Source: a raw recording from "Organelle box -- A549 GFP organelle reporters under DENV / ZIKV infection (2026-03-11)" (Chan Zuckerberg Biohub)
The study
Live human lung adenocarcinoma cells (A549), each well carrying one GFP-tagged organelle marker, were imaged in 3D every 6 h on a spinning-disk confocal. Conditions are dengue virus, Zika virus and two uninfected replicate wells.

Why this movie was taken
It is one of 9 dengue fields filmed with this marker, all from well C6; fields may overlap and are not independent replicates. It belongs to a systematic collection and was not chosen for what it shows, so it may be uneventful. Left panel: GFP-tagged GOLGA2, a Golgi apparatus marker, as a maximum projection that may not span the whole cell depth, shown with gamma 0.7; the brightest parts can saturate. Right panel: the same field in label-free phase, one plane, reconstructed from brightfield. Scale 0.353 µm per pixel. There are only 4 frames, at 0, 6, 12 and 18 h after the first; filming began a few hours after virus was added, exact delay and dose not given. No channel reports which cells are infected. Cells can move, divide or detach unseen between frames. Bleaching, drift and focus are not corrected.

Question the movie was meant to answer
What do the Golgi marker and the cells look like over 18 h in a dengue-exposed well, and does anything change?

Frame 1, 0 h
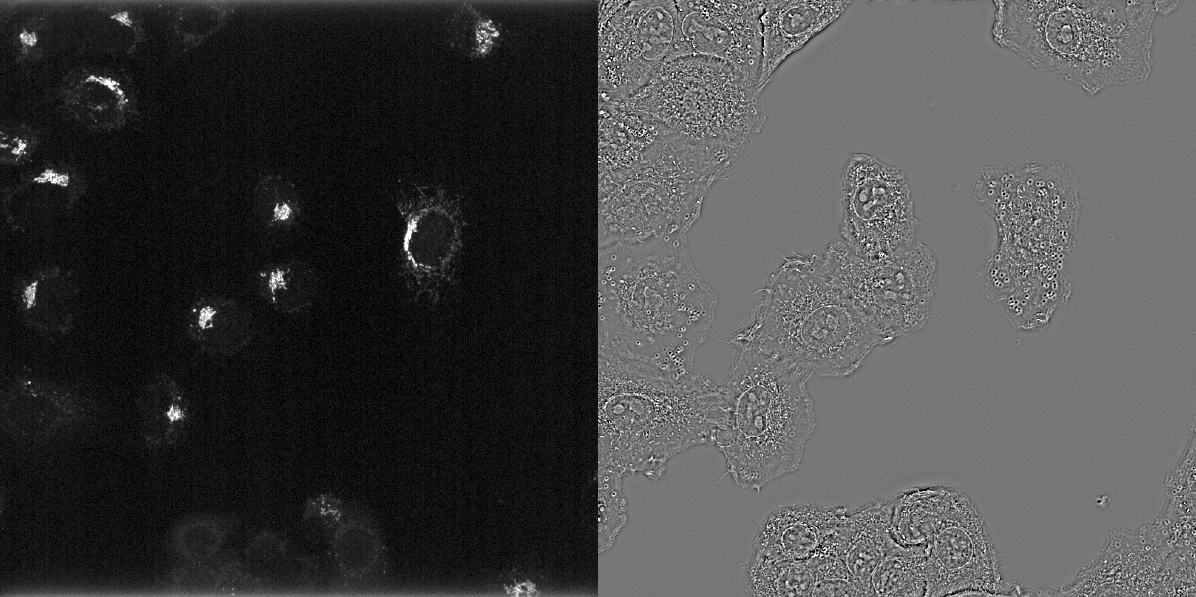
These A549 cells are running their secretory pathway from compact Golgi ribbons. GOLGA2 (GM130) is a matrix protein on the cis face, where it helps tether vesicles arriving from the ER and link stacks together. In most mammalian cells, dynein gathers those stacks beside the centrosome, which fits the dense, lobed GOLGA2 cluster against one side of the nucleus in most marked cells here. Dengue depends on this route: it is known to replicate on ER membranes, bud into the ER lumen, and mature through the Golgi, where furin cleaves prM. The experiment asks whether the organelle's shape changes as infection proceeds.

The cells are flat, spread islands with clear nuclei and nucleoli and open substrate between them, with no obvious widespread cell death. Their Golgi already vary: one upper-left cell has an arc along its nucleus, and a lower cell has dispersed fragments. Several in the lower cluster carry only faint haze, perhaps from low expression or Golgi outside the projected depth. The isolated cell stands out, with GOLGA2 wrapping its nucleus and extending into a peripheral network, possibly ER-like or tubular, and its cytoplasm packed with round vesicles or droplets. That could be stress, high marker expression or infection; nothing here identifies infected cells.

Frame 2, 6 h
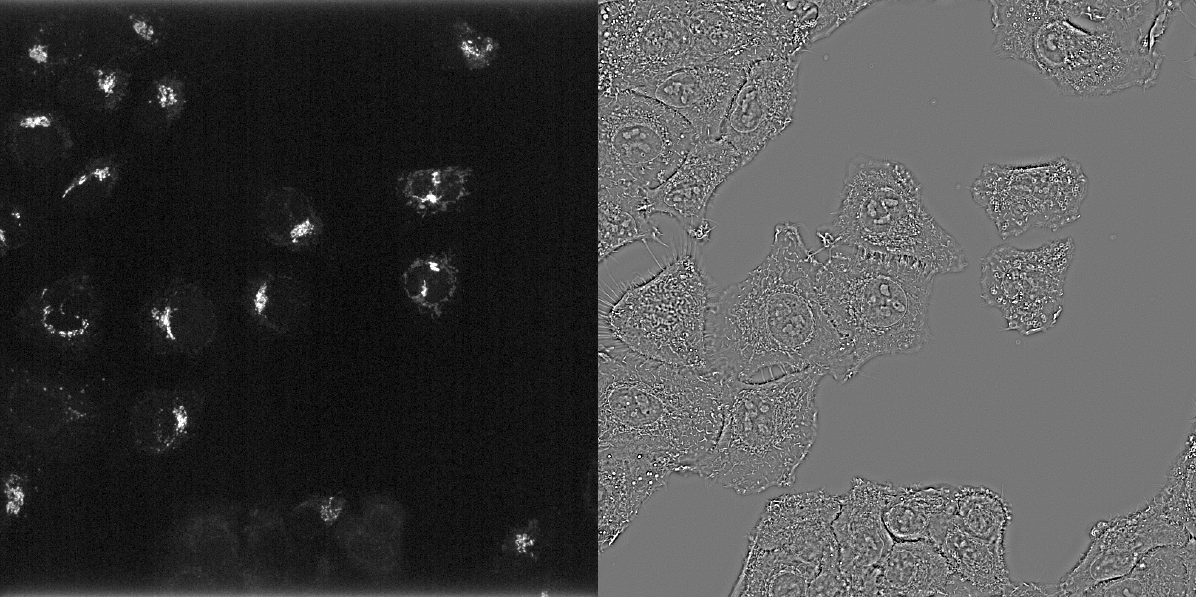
The isolated cell most likely divided: two smaller cells now occupy its footprint, both carrying its unusual perinuclear GOLGA2 network. In other mammalian cells, CDK1 phosphorylates GM130 during mitosis, the ribbon breaks up, and each daughter rebuilds it (PMC9263219). Each new cell holds two bright Golgi masses in a perinuclear net, possibly twin clusters that have not yet merged. Both cells are still full of round vesicles or droplets, now more tightly packed, so the parent's load seems to have been shared out rather than cleared. Apparent division argues against the parent having been severely stressed, though it does not settle infection.

At the left, a thick, contracted cell trailing retraction fibres has its Golgi strung as separate beads around the nucleus. It sits where a flat cell with a compact ribbon lay at 0 h and is probably that cell. Ribbons are known to unlink in G2 while the cell margin retracts ahead of mitosis (PMC10941482), so it may be preparing to divide; contraction alone, stress or infection could look similar. Upper-left cells have rearranged too much to trace confidently.

The central cells keep compact ribbons, shifted around their nuclei, so Golgi dispersal is not general.

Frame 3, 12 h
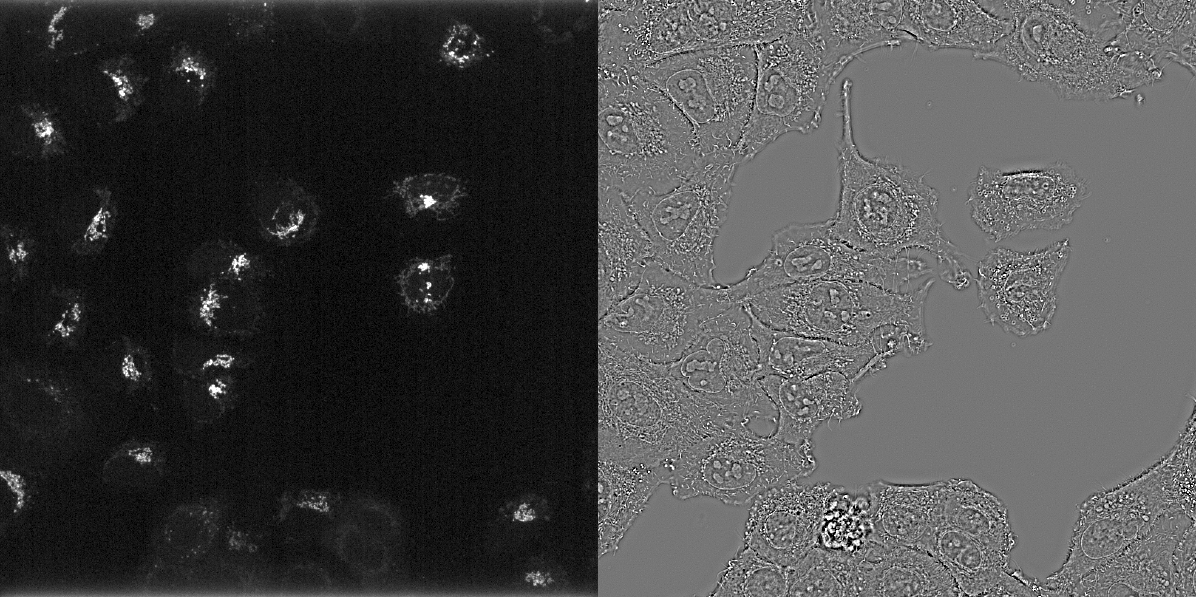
The population is still growing and migrating. Its Golgi ribbons stay gathered, but several are becoming looser and more granular. The central cluster now has more, smaller cells, each with its own Golgi, including two close neighbours that could be sisters; division is likely, though some could have moved in. No strung-bead Golgi remains at the left, where two flat cells now hold loose but gathered GOLGA2 clusters. If these come from the contracted cell, it divided and its beading was reversible, which fits pre-mitotic unlinking better than progressive viral damage.

In the upper central cell, the compact ribbon has opened into a cup along the nucleus as the cell extends a long thin process, so shape change may be redistributing its stacks. The upper-right cell's Golgi has opened into a ring of separate pieces. In the isolated pair, the upper cell's twin masses have become one, supporting merging, while the lower cell's remain separate; both keep the network.

In the bottom island, one cell appears to have collapsed into a blebbed, vesicle-like clump with only a faint patch of GOLGA2, probably dying. Two other dengue-well fields also hold such clumps at this time, and three uninfected fields show none as clear. That makes a link to infection plausible, though one death here cannot be pinned on dengue.

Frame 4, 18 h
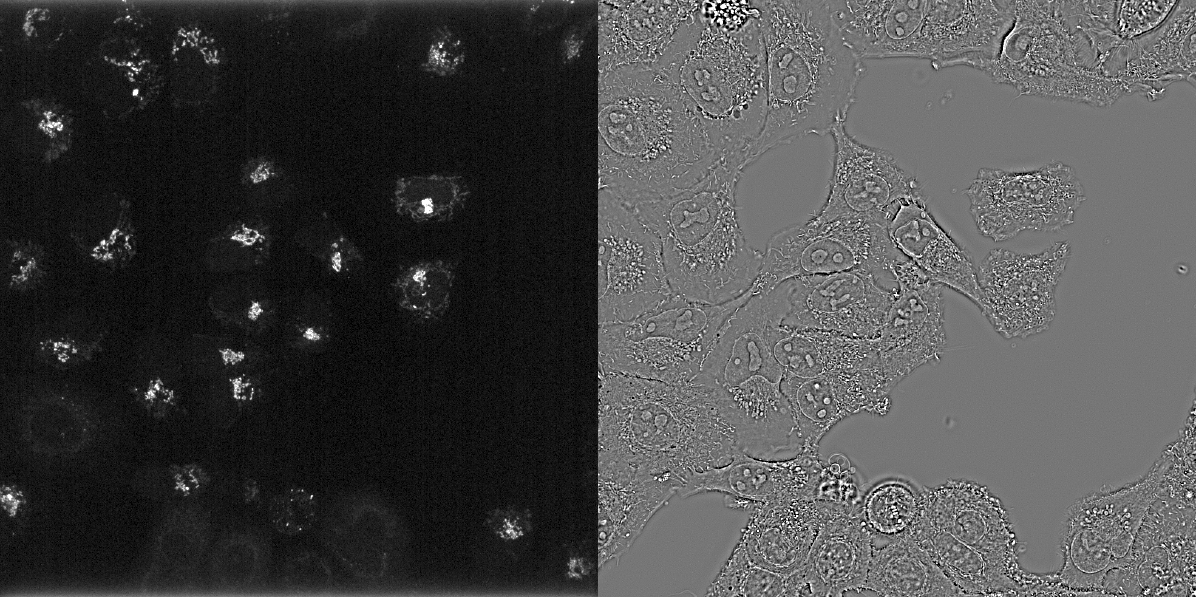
Cells in this dengue-exposed field are still dividing, but many now hold looser Golgi than uninfected cells do. Where the upper central cell lay, two smaller cells sit side by side, each with its own GOLGA2 cluster, so it probably divided. Its cup-shaped ribbon at 12 h may therefore have been pre-mitotic unlinking rather than only an effect of shape change. The large cell below has probably divided too, since two small clusters replace its broad one. In the isolated pair's lower cell, the separate masses have mostly gathered into one.

In the bottom island, a cell has rounded up beside the blebbed clump. It is probably the cell that held a gathered cluster here before, and its GOLGA2 is now scattered puncta, as expected in mitosis, though early death could look similar.

In the upper left, one gathered Golgi has broken into spread fragments, its mean radius rising from about 3 to 5 µm, in a still-flat cell fringed by small dark vacuoles or droplets; its neighbour's has opened into a wide arc. Infection could do this, but so could stress or the cell cycle. A second blebbed clump, probably dying, lies nearby.

The typical Golgi cluster here has a radius of about 2.9 µm, against 2.4 µm in three uninfected fields, where ribbons tightened as cells crowded. That fits an effect of infection, but density and well differences remain possible, and no marker shows which cells are infected.

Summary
The Golgi receives cargo from the ER at its cis face, where GOLGA2 helps tether vesicles and link stacks into a ribbon, usually beside the centrosome. Dengue virus is known to mature through this route. At 0 h most marked cells held a compact juxtanuclear ribbon, with a few arced, dispersed or faint. By 6 h the isolated, vesicle-filled cell had probably divided into two cells that kept its GOLGA2 network and its vesicles. A contracted cell at the left had a beaded Golgi; at 12 h two flat cells with gathered Golgi lay there, so it may have been about to divide. The central cluster gained smaller cells by 12 h and again by 18 h, each with its own Golgi, most likely through division. Visible GOLGA2 clusters rose from about 14 to about 24, though some cells may have entered the field. From 12 h several ribbons looked looser and more granular. One bottom-island cell probably died by 12 h. By 18 h another there had rounded up with scattered puncta, an upper-left cell had a fragmented Golgi while still flat, and a second clump, probably dying, lay beside it.

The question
The movie answers this partly. Gathered clusters predominate in all four frames, alongside continued spreading and probable division, so there was no general Golgi dispersal or widespread death. Comparison with other fields suggests a milder change. The median Golgi radius here went from about 2.6 µm at 0 h to 2.9 µm at 18 h, a shift too small to be sure of in this field alone. In three uninfected fields it fell from about 2.8 to 2.4 µm. Three dengue fields together, including this one, had clearly looser Golgi than those uninfected fields at 12 and 18 h, but not at 0 h. Blebbed clumps also appeared in all three dengue fields by 12 h, with none as clear in the uninfected ones. In other cell types, flavivirus infection spreads GM130 staining by 48 h (PMC8648732), so an early effect is plausible. It is not proven: the dengue fields share one well and may overlap, the uninfected fields were or became more crowded, and no marker shows which cells are infected. More wells matched for density, and later times, are needed.

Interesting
1. The isolated cell's GOLGA2 network appears in both probable daughters and lasts to 18 h. Uninfected fields also contain cells with bright GOLGA2 spread around the nucleus that persists, so infection is not needed for such a pattern. GOLGA2 may spill onto ER or tubules when overexpressed, a state passed on through division. I am fairly confident of the persistence, but not of the cause. Co-imaging an ER marker and sorting cells by GFP level would test it.

2. Two ribbons opened before probable divisions: the left cell's beaded Golgi at 6 h and the upper central cup at 12 h. In other mammalian cells, ribbon unlinking in G2 is needed for mitotic entry (PMC9263219). Confidence is low to moderate, since both cells were also changing shape and the 6 h gaps hide the divisions. Imaging every 10 minutes with a cell-cycle reporter would separate the two.

3. In the upper left at 18 h, the fragmented Golgi sits in a flat cell fringed by small dark vacuoles or droplets, near a probable dying clump. Another dengue field shows several cells at 18 h ringed by larger vacuoles, a pattern I did not find in three uninfected fields, although those do contain droplet-rich cells. This could be local infection or stress. The fragmentation is clear, but its link to the vacuoles or clump is weak. Staining the same field for dengue envelope protein or dsRNA, lipid droplets and cleaved caspase-3 would test it, with uninfected wells as controls.

